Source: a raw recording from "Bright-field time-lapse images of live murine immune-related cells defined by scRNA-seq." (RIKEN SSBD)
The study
The depositors filmed single live mouse cells, then isolated each with an automated cell picker and assigned its type by single-cell RNA sequencing. One set covers three cell lines (T cell, leukemia, hematopoietic progenitor); the other covers primary blood CD4+ T, CD8+ T and B cells.

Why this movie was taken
It is one of many recordings pairing a cell's bright-field appearance over time with its sequenced type. This cell was assigned to the leukemia line; the three lines were apparently imaged as a mixture (inferred from the file name). No treatment, stimulus or control is recorded; medium, temperature and substrate are unknown. Greyscale transmitted light, Nikon Ti2-E, 20x objective, one focal plane, no fluorescent marker; brightness is optical contrast and depends on focus. 30 frames, 1 min apart, 0 to 29 min. The field is a 32 x 32 µm crop, apparently re-centred on the cell in each frame, so travel across the dish cannot be read. Frames were enlarged 4x (0.08 µm per pixel as shown; original 0.32 µm), with fixed contrast and no averaging or dropped frames.

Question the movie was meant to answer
What do this cell's outline, size and internal texture look like in bright field, and do they change over 29 min?

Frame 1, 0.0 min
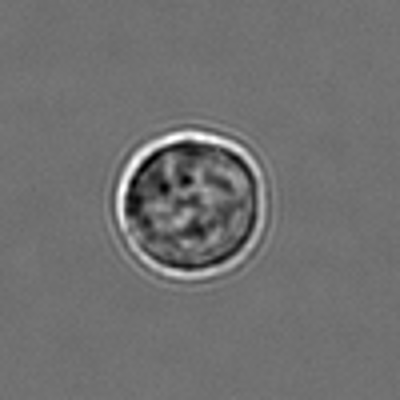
This is a single mouse leukemia-line cell, its type assigned by sequencing after filming. Blood-lineage cells like this usually grow loose in suspension, where an actin-myosin cortex under the membrane pulls against internal pressure and rounds them up. In many leukemic lines a large nucleus with prominent nucleoli fills most of the cell, leaving a thin rim of cytoplasm with mitochondria, vesicles and sometimes lipid droplets. With no stimulus recorded, the movie asks how much the surface and contents of such a cell rearrange by themselves in half an hour.

At the start the cell is rounded and apparently intact: it is about 11 µm across, with a sharp, continuous edge and no bleb, protrusion, uropod or cleavage furrow, so it shows no sign of polarised migration or division. Only a faint angularity at its upper edge and a flatter side break the circle, perhaps from slight unevenness in cortical tension. The interior is coarsely mottled, with two compact dark bodies near each other and denser material against one side. These could be granules, lipid droplets, mitochondrial clusters or nucleoli; without a label, and with contrast that depends on focus, I can't tell, nor can I trace the nuclear boundary. An intact outline suggests viability but doesn't prove it.

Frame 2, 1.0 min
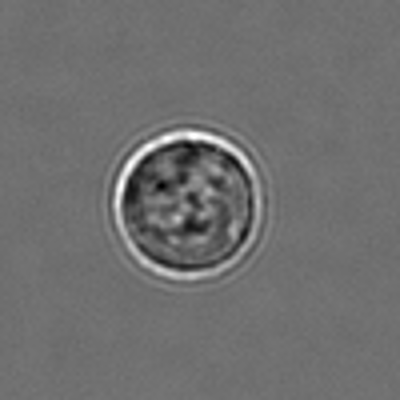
The cell keeps its surface nearly still while its contents shift within a minute. It holds its size, and the flatter side has bulged out slightly to give a rounder outline. A cortex evening out its tension would do this, but the change is small enough that a slight turn of a loose cell could too.

Inside, one of the two compact dark bodies stays sharp while its neighbour fades to a weak spot, and dark material gathers under the upper cortex. The finer mottling changes, but most of the coarse layout survives, turned clockwise by about 5° at most. The lower central dark cluster and the denser side remain recognisable, which argues against a large rotation of the whole cell. Small organelles probably moved, or rose and sank through the focal plane, by motor transport or random jostling by the active cytoskeleton; a small tilt or focus drift could add to this. One interval can't separate these, and fading doesn't mean the body was lost.

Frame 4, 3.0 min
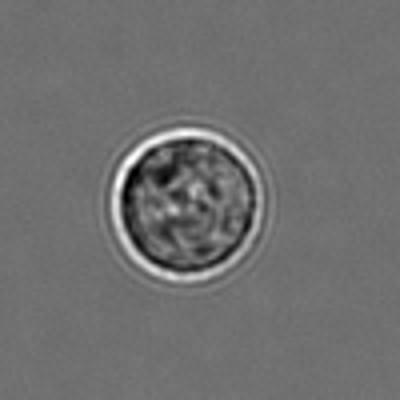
The cell keeps rearranging its contents behind a steady, tense cortex. It stays round and close to its starting size, with no bleb or protrusion, and one short stretch of edge beside the denser side is slightly flatter.

The compact dark body that stayed sharp has become part of a broader patch about 2 µm across: it had widened by 2 min and remained broad at 3 min. The patch also lies about 0.8 µm clockwise of where the sharp body was at 1 min. Organelles probably gathered there, by motor transport or chance encounters in the crowded cytoplasm, though bodies overlapping in depth or a shift in focus would look the same. The patch could also be nuclear material, such as a nucleolus coming into focus.

The lower central cluster, which I used as a landmark against rotation, holds until 2 min and then breaks into fainter streaks by 3 min. A small clockwise turn would account for the travel of the patch, but not for the change below it. A tilt, or separate movement in depth, must be added.

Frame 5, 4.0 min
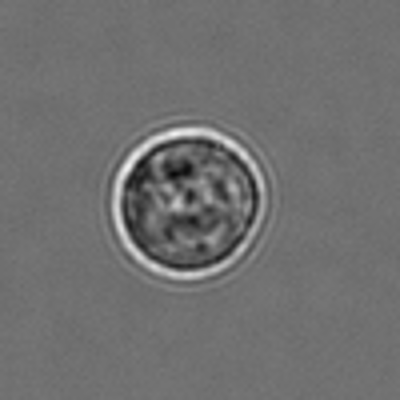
The cell's contents swing clockwise together this minute, while its volume stays steady and its cortex looks slightly less even. Diameter stays near 11 µm, but the outline is a little more angular, with flatter stretches on the upper right and lower right meeting in a blunt shoulder. Small local differences in cortical tension would do this, as would a slight turn of an imperfect sphere. No bleb or protrusion forms.

Most of the interior turns by about 9° and also shifts about 0.4 µm away from the denser side. The broad dark patch stays together, moves the same way and now looks two-lobed, so it probably holds at least two close bodies rather than one fused mass. Near the lower edge the turn and the shift nearly cancel, which is why a spot there barely moves while it becomes more compact. The denser side, a landmark until now, fades markedly. All parts of the interior share the motion, so a loose cell turning and tilting slightly, or a nucleus turning with its surroundings, explains it better than independent organelle transport. Focus drift alone can't turn the layout.

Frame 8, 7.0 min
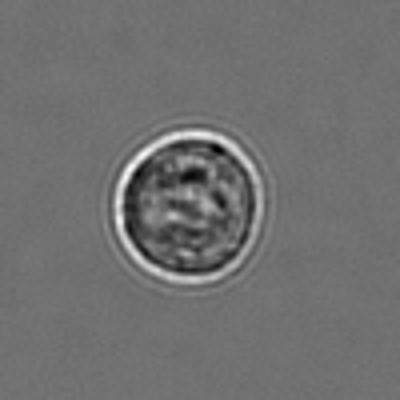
The cell keeps its cortex taut and its size near 11 µm, while its contents move as a group, first on and then back. The blunt shoulder softens and no bleb forms, so that angularity was probably a passing tension difference or a slight turn.

The two-lobed patch comes apart by 5 min into a sharp body and a fainter neighbour about 1.5 µm away. They are probably the two compact bodies seen at the start, because the whole interior at 0 min, turned clockwise by about 25°, resembles that at 5 min. The cell, or its contents as a unit, has therefore turned gradually, and the patch was two bodies seen close or overlapping. At 6 min the contents shift about 0.4 µm toward the upper edge and turn a little further; at 7 min they shift back by about 0.5 µm and largely undo the turn. A brief tilt and return of a loosely held cell would do this, and local change comes on top, since the sharp body broadens and the central spots and streaks differ.

A new dark spot under the upper right cortex appears at 5 min and persists, perhaps a vesicle or granule held near the cortex or brought into focus. The denser side returns strongly at 6 min and partly softens at 7 min, as a tilt out and back could also produce.

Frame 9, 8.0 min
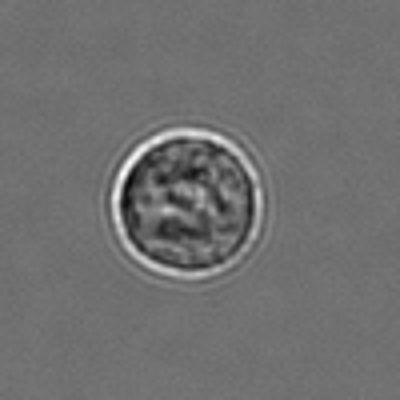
The cell keeps its rounded, tense cortex and stays near 11 µm across, and its contents turn slightly clockwise while keeping their layout. The outline is, if anything, slightly more even, with no bleb or protrusion.

The interior as a whole fits its state a minute earlier unusually well after a turn of about 6°: the main dark body edges to the right and the elongated body on the right side slides down. A loose cell settling or being nudged would turn like this without any change in the cytoplasm.

Local changes are added to the turn. The main dark body weakens and turns ragged as its neighbour darkens, as expected if separate organelles shift in depth or loosen from a cluster. The lower central material thickens into a broad patch. The spot under the upper right cortex, which I described as persisting, has now largely faded, so it was probably not firmly held there. Some bodies fade as others darken, so uniform focus drift alone is a poor explanation. Local organelle motion, by motors or cytoskeletal jostling, remains likely but unproven.

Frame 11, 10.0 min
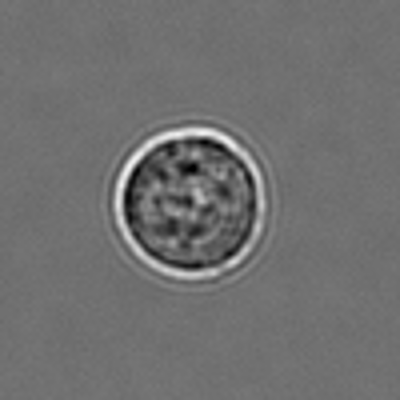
The cell keeps a stable coarse layout but swings it back counterclockwise, while finer contents keep shifting. From 9 to 10 min the interior turns by about 10°: the main dark body moves slightly left, the body on the right side rises by about 1 µm and the lower-left material moves down. The relative order of the main body, the central streak and the lower material survives, so this is a turn in the plane with no large roll. It reverses the direction of the previous interval, as rocking of a loosely held cell would.

The main body is compact and very dark again by 9 min and stays dark at 10 min. Its ragged look at 8 min was therefore brief, and depth or focus explains it better than a cluster coming apart. The lower patch narrows, then resolves into two or three smaller bodies by 10 min. Small organelles probably also shift locally within the crowded cytoplasm, but the inner rim darkens around much of the cell, so a focus change could contribute.

The cortex holds the diameter near 11 µm, with only a faint shoulder returning at the upper right and no bleb or protrusion.

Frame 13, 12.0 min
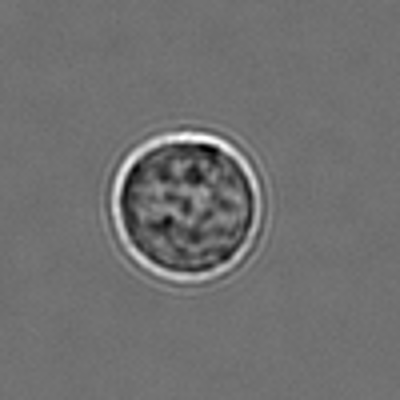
The cell turns its contents clockwise again over these two minutes, in much the same coarse layout, while the finer bodies are redrawn. The main dark body, the central streak and the lower bodies keep their order and together turn by about 10°, undoing the previous counterclockwise swing. Rocking in the plane with no large roll fits this best.

The main body is compact and very dark at 11 min, then rounder and paler at 12 min, while the lower-left body sharpens, darkens and rises with the turn. Opposite changes in darkness on the two sides don't fit uniform focus drift, but organelles shifting separately in depth or a small tilt would both explain them.

A small ring below the centre at 11 min is gone a minute later. It could be a vesicle or just neighbouring bodies overlapping, so I don't count it as a new structure. Dense material lies against the upper right cortex at 12 min, where spots have come and gone before.

The cortex stays taut near 11 µm and the faint shoulder there softens, with no bleb or protrusion.

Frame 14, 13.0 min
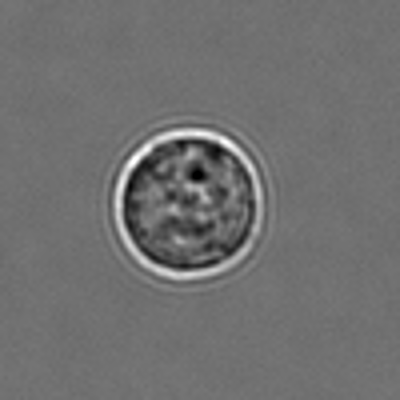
The cell probably keeps the same main dark body from 12 to 13 min and only moves it back into focus, while its layout swings counterclockwise again. The body is compact, round and very dark at 13 min, in nearly the place where it looked paler and broader a minute earlier. A strongly refracting object such as a lipid droplet or dense granule would behave this way, though a nucleolus remains possible.

The lower-left body does the opposite, losing its sharpness as a diffuse band spreads across the lower centre. This reverses the 12 min exchange, and the interior as a whole turns back by roughly 5-10°. Slight rocking of the cell or its nucleus, with a tilt, is now the likelier account, although organelles moving separately in depth must add to it. The dense material under the upper right cortex softens and broadens inward, again without a lasting attachment there.

The cortex holds the diameter near 11 µm. Its upper left and upper right flatten faintly, within the small shape changes seen before, and no bleb or protrusion forms.

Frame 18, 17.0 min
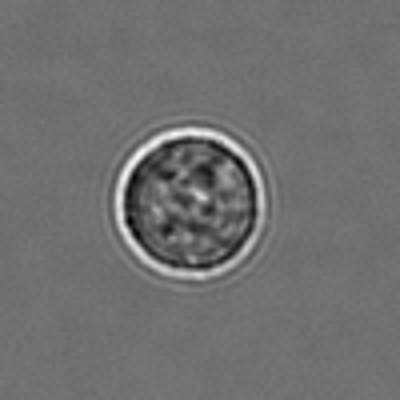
The cell swings its whole visible interior one way and then back. From 13 to 14 min the layout turns counterclockwise by about 14°, nearly equally in the centre, half-way out and close to the cortex. It then turns clockwise by about 8° in each of the next three minutes. The main dark body rides with it, from right of the midline to nearly above the centre at 14 and 15 min, then right again by 17 min. Because material near the edge shares the motion, the whole cell probably rocks, since a nucleus turning alone would leave the rim behind. Thermal jostling or fluid motion could turn a loose cell this far, so no motor needs to be involved.

The body stays very dark to 15 min, then weakens abruptly to a short slanted patch at 16 min and a broad, paler one at 17 min. It was more likely displaced in depth or tilted than lost. A compact lower-left body is dark again at 17 min, repeating the 12 min pairing with a paler main body, but the main body had already faded at 16 min without it, so separate organelle movement is added to the rocking. Pale streaks beside the main body at 15 min are gone a minute later, so I don't read them as fibres.

The cortex makes the cell briefly oval at 14 min, about 0.4 µm wider than tall, and round again at 15 min. The right edge flattens slightly at 16 min and partly rounds out by 17 min; no bleb or protrusion forms.

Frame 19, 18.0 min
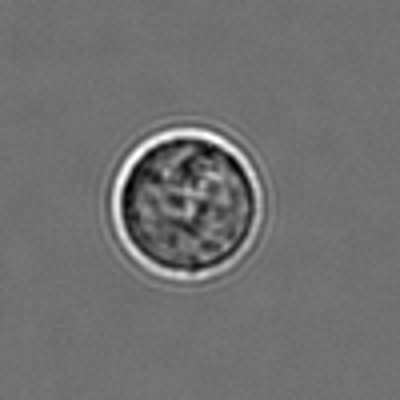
The cell's contents turn counterclockwise by about 10° this minute and shift about 0.5 µm to the left, so the centre takes part in the movement as well as the upper interior. The two central dark spots lie close to the middle, where a turn moves things little, so their near-stillness doesn't argue against one. A loosely held cell rocking and tilting slightly would produce both the turn and the shift.

The upper interior changes most. The broad, pale main body is no longer a single patch: finer spots and pale gaps occupy its place, and dark material stretches from beside it up to the upper right cortex. The body may have moved out of the focal plane, or a loose cluster of organelles may have spread. This makes a single persistent body, which I favoured at 13 min, less certain. The lower-left body fades at the same time, so the two no longer trade places as they did at 12 and 13 min, and the rocking can't be their only cause.

The cortex holds the cell round near 11 µm. It shows only a faint unevenness at the lower edge, and no bleb or protrusion.

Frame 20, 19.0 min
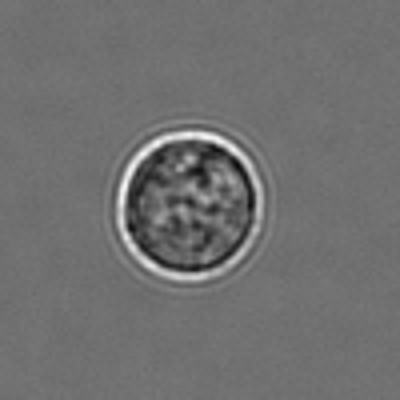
The cell undoes the sideways shift of the previous minute, and its layout comes back into a recognisable form. The contents move about 0.7 µm to the right, mainly in the upper half, and the interior now resembles that of 17 min turned counterclockwise by about 10°. The disorder at 18 min was therefore probably a brief tilt or change of depth, more than a lasting dispersal of the bodies.

The match to 18 min itself is poor, so local change is also likely. The streak below the two central dark spots gives way to separate small bodies, and the central spots become a loose row of about three. The streak was probably a brief alignment of separate bodies or one plane through them. Above them, the scattered dark material condenses into a short curved body beside two small bright spots; organelles may have gathered there, or others may have come into focus. Dark material under the cortex weakens at the upper left and strengthens along the right side, which uniform defocus explains poorly.

The cortex smooths the faint unevenness at its lower edge. The cell looks a few percent narrower, too little to separate from a focus effect, and no bleb or protrusion forms.

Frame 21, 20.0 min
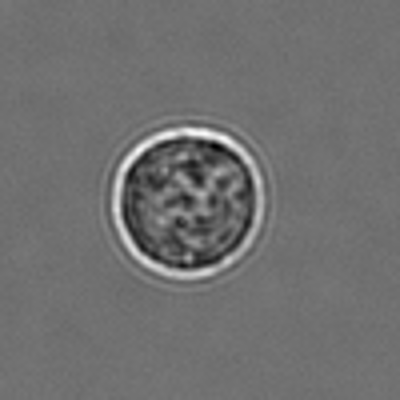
The cell, or its contents as a unit, turns slightly this minute. The matching bodies shift coherently: the curved body and the two small bright spots above it move leftward, bodies on the right move up, those on the left move down, and the lower pair moves to the right. Together they fit a counterclockwise turn of roughly 10° about the centre. A loosely held sphere could be turned by fluid motion, thermal jostling or weak cortical activity; nuclear rotation would be less able to carry material near the edge along too.

This is another step of the rocking seen in earlier intervals, no larger than before. Turning doesn't explain everything: the bright spots separate and fade, the lower bodies regroup, and a new bright spot appears beside the lower cortex, so a small tilt, focus change or local organelle motion must also contribute.

The cell regains the few percent of width it seemed to lose at 19 min, so that wasn't sustained shrinkage. Its upper left flattens faintly, with no bleb or protrusion.

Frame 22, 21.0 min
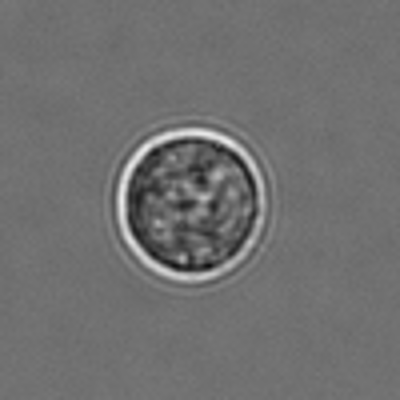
The cell nearly stops turning this minute, and most of its contents keep their places. The interior fits its state at 20 min closely, with at most a further 3° counterclockwise. The dark bodies above and right of the centre hardly move. The bright spot beside the lower cortex does the opposite of the rest and slips left by about 0.7 µm, and dark material on the left moves slightly downward. These are local movements at the rim, or a slight change of depth there, and no reversal of the whole turn.

The two central dark spots become one elongated body, while the lower pair fades into a thin streak. Bodies at the upper right also fade as dark material strengthens along the left cortex. Uneven changes like these could follow a tilt or organelles shifting in depth; an apparent merger needn't be fusion.

The cortex rounds out the faint upper-left flattening, but the cell becomes slightly oval, about 0.2-0.3 µm taller than wide, less than one original pixel. A small tension difference or a tilt of an imperfect sphere would do this. No bleb or protrusion forms.

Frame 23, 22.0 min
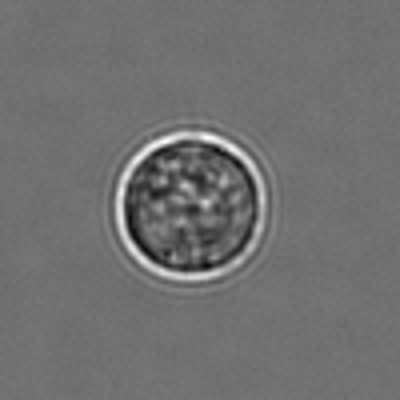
The cell returns from its slight oval to a rounder shape without clearly changing size: it loses about 0.2 µm of height and gains nearly as much width, as its upper left and upper right flatten to a blunt apex. A local rise in cortical tension, pushing fluid cytoplasm sideways at constant volume, would do this, as would a slight tilt of an imperfect sphere. The shift is less than one original pixel, and no bleb or protrusion forms.

The contents shift as a group by about 0.4 µm, down and to the right, with almost no turn. A tilt would carry material this way without moving the edge; squeezing from above could also displace the upper contents. The bright spot beside the lower cortex goes against the rest and moves left again by about 0.7 µm, so it probably moves on its own or lies at another depth. The dark body on the left moves slightly downward and darkens, the elongated central body shortens and now lies nearer the centre, its right-hand neighbour fades, and the lower streak gives way to a diffuse patch. A small tilt combined with local organelle movement fits best.

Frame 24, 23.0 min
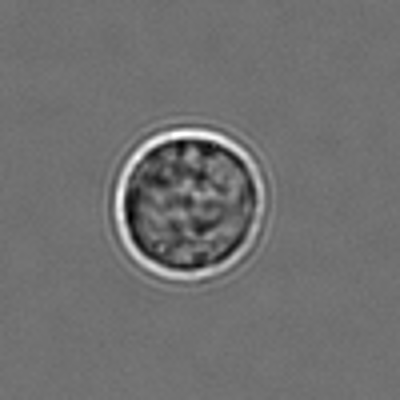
The cell probably rolls slightly back, or its contents shift back as a group. Most matching dark and bright bodies move about 0.5-0.9 µm toward the upper edge relative to the outline, and several also move left. A tilt of a loose sphere about a horizontal axis would carry bodies above or below its mid-plane this way without moving the edge. A shift of the nucleus and its surroundings would look similar. The move reverses the downward and rightward shift of the previous minute, which fits rocking better than sustained rolling.

The dark body on the left also moves up after slipping down in the last two intervals. The interior may turn clockwise by a few degrees as well, and the bright spot beside the lower cortex moves left for a third minute and now upward. The dark body above the centre barely moves, however, and the lower central patch sharpens, so local or depth movement also contributes.

The cortex narrows the cell very slightly and leaves its height unchanged. The cell stays round and near 11 µm, with no bleb or protrusion.

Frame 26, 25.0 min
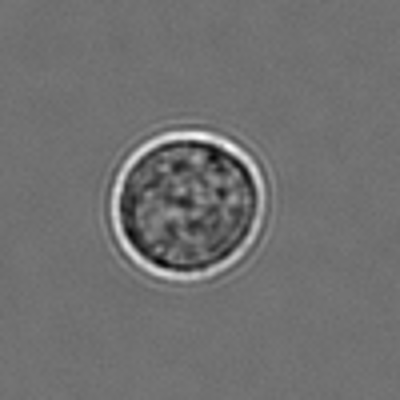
The cell turns its contents clockwise together at 24 min and then stops. The central, middle and outer parts of the interior all turn by about 9°, so a loose cell rocking as a whole explains this minute best. From 24 to 25 min the layout nearly holds, with at most a slight turn the other way: the central dark body, the compact one to its right and the dark material under the upper right cortex keep their places. The upper-left contents change too much in that minute to be followed. The group shift toward the upper edge at 23 min therefore doesn't continue as a sustained roll.

The cortex flattens briefly in one place and then another, while the cell keeps its size near 11 µm. The lower left straightens into a facet with a blunt corner at 24 min and rounds out by 25 min, when the upper right flattens and the cell widens by about 0.3 µm. Small passing differences in cortical tension could do this, as could an imperfect sphere turning or tilting. No bleb or protrusion forms.

A bright spot at the lower left dims at 24 min and reappears in nearly the same place at 25 min, as an organelle briefly leaving focus would.

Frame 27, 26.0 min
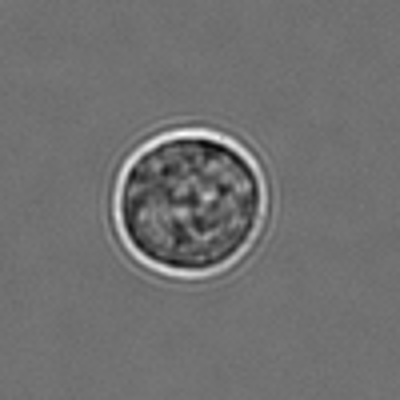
The cell's contents swing back counterclockwise by about 8°, undoing most of the clockwise turn of 24 min, so its interior rocks back and forth. The lower half shows this most clearly: its central bodies shift right by about 0.4-0.5 µm, along with a pale curve beneath them. The dark body near the top probably moves left by about 1 µm and slightly down, the same direction, though the upper half has changed too much for a firm match.

The central dark body moves little, as anything near the centre of a turn would, but the compact body to the right also nearly holds its place, and a turn should have carried it up. The motion is therefore not perfectly rigid: a tilt or separate organelle movement is added to the turn. A bright spot also appears right of centre while the lower-left one fades, so bodies probably change depth too.

The cortex stays near 11 µm, and the cell remains about 0.4 µm wider than tall. It flattens faintly at the upper left, as it has done before, while the upper right remains flattened. No bleb or protrusion forms.

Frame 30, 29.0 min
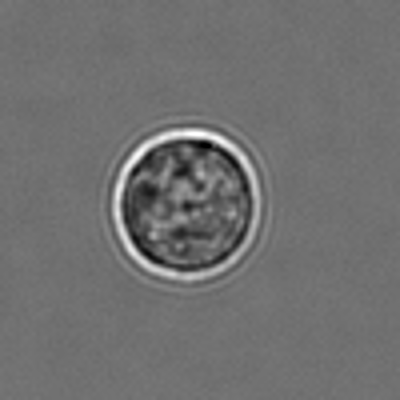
The cell ends the movie as it began, keeping a taut cortex around contents that rock and rearrange. The layout probably turns clockwise by about 10° at 27 min, and then counterclockwise at 28 and 29 min, though the last two matches are too poor to be sure. A compact dark body appears near the upper cortex at 27 min, blurs at 28, and by 29 min a sharp body lies further left with a very dark patch against the upper right cortex. If it is the same body, it moved counterclockwise with the rest, whereas a bright spot at the lower left probably drifts about 1 µm clockwise. The central dark spot nearly holds place, as it would under a turn about itself. Rocking with tilt and some separate organelle movement fits best.

From 27 to 29 min the cell narrows by about 0.4 µm, little more than one original pixel, with height almost unchanged. The upper right rounds out, then the upper left flattens again, as passing cortical tension or a small turn could produce.

Over 29 min the cell stays round and near 11 µm, without sustained swelling or shrinkage, blebbing, polarisation or division. Its coarse dark bodies have lost contrast: in the last ten minutes the internal contrast is about 15% lower than in the first ten, while the bright edge is unchanged. Dense bodies may have dispersed or left the focal plane. Bright field can't tell active transport from passive jostling, tilt or focus changes.

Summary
A rounded blood-lineage cell is usually kept spherical by an actin-myosin cortex pulling against internal pressure, while motors and cytoskeletal jostling stir the organelles inside. In living Jurkat T cells, small particles move less after ATP depletion or myosin II inhibition (PMC8222795). This leukemia-line cell fits that picture. From 0 to 29 min it stays near 11 µm across, becoming slightly oval, by 0.2-0.4 µm, only briefly (4, 14, 21, 25-26 and 28 min). It forms no bleb, protrusion or furrow.

Its contents change every minute, but much of the change is shared motion. The layout turns clockwise by about 25° from 0 to 5 min, carrying the two dark bodies of the first frame with it, then rocks to and fro by about 5-15° a minute. The clearest swings are counterclockwise at 14 min, clockwise at 15-17 min, counterclockwise at 20 min and clockwise at 24 min. Small group shifts that reverse within a minute (6-7, 18-19, 22-23 min) suggest tilting as well. Local change is added: the main dark body sharpens and fades, and is hard to follow after 17 min.

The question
The movie answers this well for outline and size: the cell is round, sharply bounded and near 11 µm, with no sustained change. Shape changes of 0.2-0.4 µm are about one original pixel and shouldn't be over-read.

The texture is coarsely mottled and clearly changes, but the identity of the bodies remains unresolved. One focal plane can't fully separate organelle movement from tilt or focus drift. The shape can't stand for the line: three other cells assigned to it in the same dataset elongate, ruffle at one end and carry a knob at the other, which may be a uropod or an attached neighbour, and change outline every minute. One T-line and one progenitor-line cell were closer to round. Among primary human chronic lymphocytic leukemia cells, only 10-38% polarise spontaneously, and round ones migrate less (PMC7010256), so a round, quiet state is plausible here. Injury or a different cell-cycle stage can't be excluded.

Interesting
First, the coarse layout outlasts the minute-by-minute changes. Averaged over the last ten minutes, it resembles that of the first ten turned counterclockwise by about 20°, though single frames such as 8 and 29 min don't match in place. The dark bodies could be nucleoli or other lasting contents of a large nucleus. Confidence is moderate for persistence and low for identity. DNA and nucleolar labels with fast z-stacks would test it.

Second, the interior loses contrast: about 15% overall and 20% for bodies of roughly a micrometre, mostly after 19 min, with no change at the bright edge and no rise in the number of small bright spots. The finer look late in the movie therefore comes from weaker coarse bodies. Clusters may have dispersed or sunk out of focus, perhaps as a response to imaging or the medium. Two cells of the other lines showed no such trend. Confidence is high for the fall and low for its cause. Lysosome and lipid dyes, z-stacks and reduced-light controls would help.

Third, the rocking may be passive. As a rough estimate, thermal motion alone would turn a free 11 µm sphere in watery medium by some 20° a minute about any axis, more than the typical 8° seen here, and a cell resting on the dish would turn less. Material near the edge shares the clearest swings, so the whole cell probably turns. Confidence is moderate. Surface beads and a nuclear label could separate whole-cell from internal movement, and ATP depletion or actomyosin inhibitors could test whether any of it is active.

